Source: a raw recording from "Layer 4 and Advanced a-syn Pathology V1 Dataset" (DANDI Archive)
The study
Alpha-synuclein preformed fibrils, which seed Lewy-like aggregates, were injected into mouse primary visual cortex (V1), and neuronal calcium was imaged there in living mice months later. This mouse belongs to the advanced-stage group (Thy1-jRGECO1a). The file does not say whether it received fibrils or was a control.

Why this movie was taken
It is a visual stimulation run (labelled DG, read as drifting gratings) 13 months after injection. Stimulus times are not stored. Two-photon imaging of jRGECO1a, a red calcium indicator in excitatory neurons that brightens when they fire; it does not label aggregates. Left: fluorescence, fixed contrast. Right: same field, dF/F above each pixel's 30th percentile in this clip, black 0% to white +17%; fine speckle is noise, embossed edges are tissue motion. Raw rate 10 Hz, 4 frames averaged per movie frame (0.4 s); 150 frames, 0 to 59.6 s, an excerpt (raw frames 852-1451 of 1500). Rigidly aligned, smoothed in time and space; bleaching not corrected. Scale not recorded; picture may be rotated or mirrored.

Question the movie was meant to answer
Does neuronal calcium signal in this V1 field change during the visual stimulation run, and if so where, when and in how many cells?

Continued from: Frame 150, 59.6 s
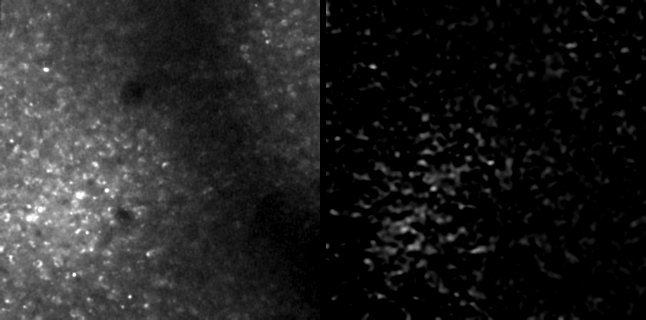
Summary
Excitatory V1 neurons report spiking through jRGECO1a: calcium enters, the indicator brightens, then calcium is cleared. Here most individual somata showed no distinct transient. The cell-rich region instead rose and fell by a few percent, at most about 10% peak to trough, about twelve times, with peaks near 3.2, 6.8, 11.6, 15.2, 21.6, 28, 33, 36.4, 40.8, 45-47.6, 51.2 and 58.8 s. The intervals were irregular, averaging about 5 s. The signal was diffuse and graded, strongest in the cell-rich region and weaker in the shadow band, as summed neuropil could be. Across the clip the far upper corner was neither reliably opposed nor coupled to it; a see-saw appeared only in some cycles, notably near 10.4, 21.6, 28 and 32.4 s. Residual sideways displacement explained only about 6% of the variation. The vessel core looked dark at peaks mainly because labelled tissue brightened around it. Depth movement and blood-volume change remain possible contributors.

Two cell-sized sources behaved differently. One, on a dim soma beside a constantly bright cell, climbed from 48.8 s to roughly 90% above rest at 50.4 to 50.8 s and faded by 55.2 s. The other, in the vessel shadow, was bright in the first 6 s, again at about 11 to 15 s, and for 7 to 8 s from 50.8 s, always at the same place. A third, across the band, probably fired briefly at 5.6 to 8.8 s. Signal outside the cell-rich region was lower at the end, possibly through bleaching.

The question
The movie answers this partly. Signal changes repeatedly, mainly in the cell-rich region, but these changes cannot be assigned securely to neuronal calcium. The 9.6 s frame shows smeared somata with dark pits in dF/F, the 34.0 s frame a low, and the 59.6 s frame patchy signal broken into streaks. Two sources showed convincing single-cell activity, clearest at 50.4 s and 54.4 s; the shadow-band one lacks a clear resting soma, but its recurrence strengthens it. The third is a single dim event. Other spots mostly sat on bright puncta, moving edges or somata that followed the shared signal. No widespread somatic response appeared, but small ones could be hidden. Without stimulus times or treatment, neither visual drive nor pathology can be judged.

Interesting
1. The cell-rich region fluctuates loosely every 3 to 7.5 s. In mouse V1, neuropil activity is highly correlated over at least 200 µm and depends on brain state (PMC5519560), so neuropil driven by gratings or arousal is a good candidate. Calcium-insensitive GFP in V1 also changes with running and gratings, by about 1% on average at running onset (PMC12119086); the swings here are larger, but vasomotion and body movement are not excluded. I am confident that it recurs, but not of its cause. Stimulus, running and pupil records, plus a calcium-insensitive marker and a z-stack, would separate these.

2. The shadow-band source has at least three bright periods and a silent stretch from about 24 to 48 s. The last lasts far longer than jRGECO1a's half-decay of 110 to 180 ms after gratings in Thy1 lines (PMC6181368). Sustained or repeated firing is probable; slow calcium clearance or altered excitability is possible. I am fairly sure that it is neuronal, because it returns at one site independently of the shared signal. Repeated trials, higher magnification and targeted electrical recording would test this.

3. Many compact puncta stay bright throughout. Lysosomal indicator accumulation, shown with LAMP1 for jRGECO1a (PMC4846379) and reported in Thy1 lines (PMC6181368), is one explanation. However, the brightness of many compact spots above their surroundings rises and falls with the shared signal, which inert indicator should not do unless focus or optical path changes; some may be small active somata. I am sure that they persist, but unsure what they are. LAMP1 and phospho-synuclein staining of the same field, compared between fibril and control mice, would identify them and show whether pathology matters.

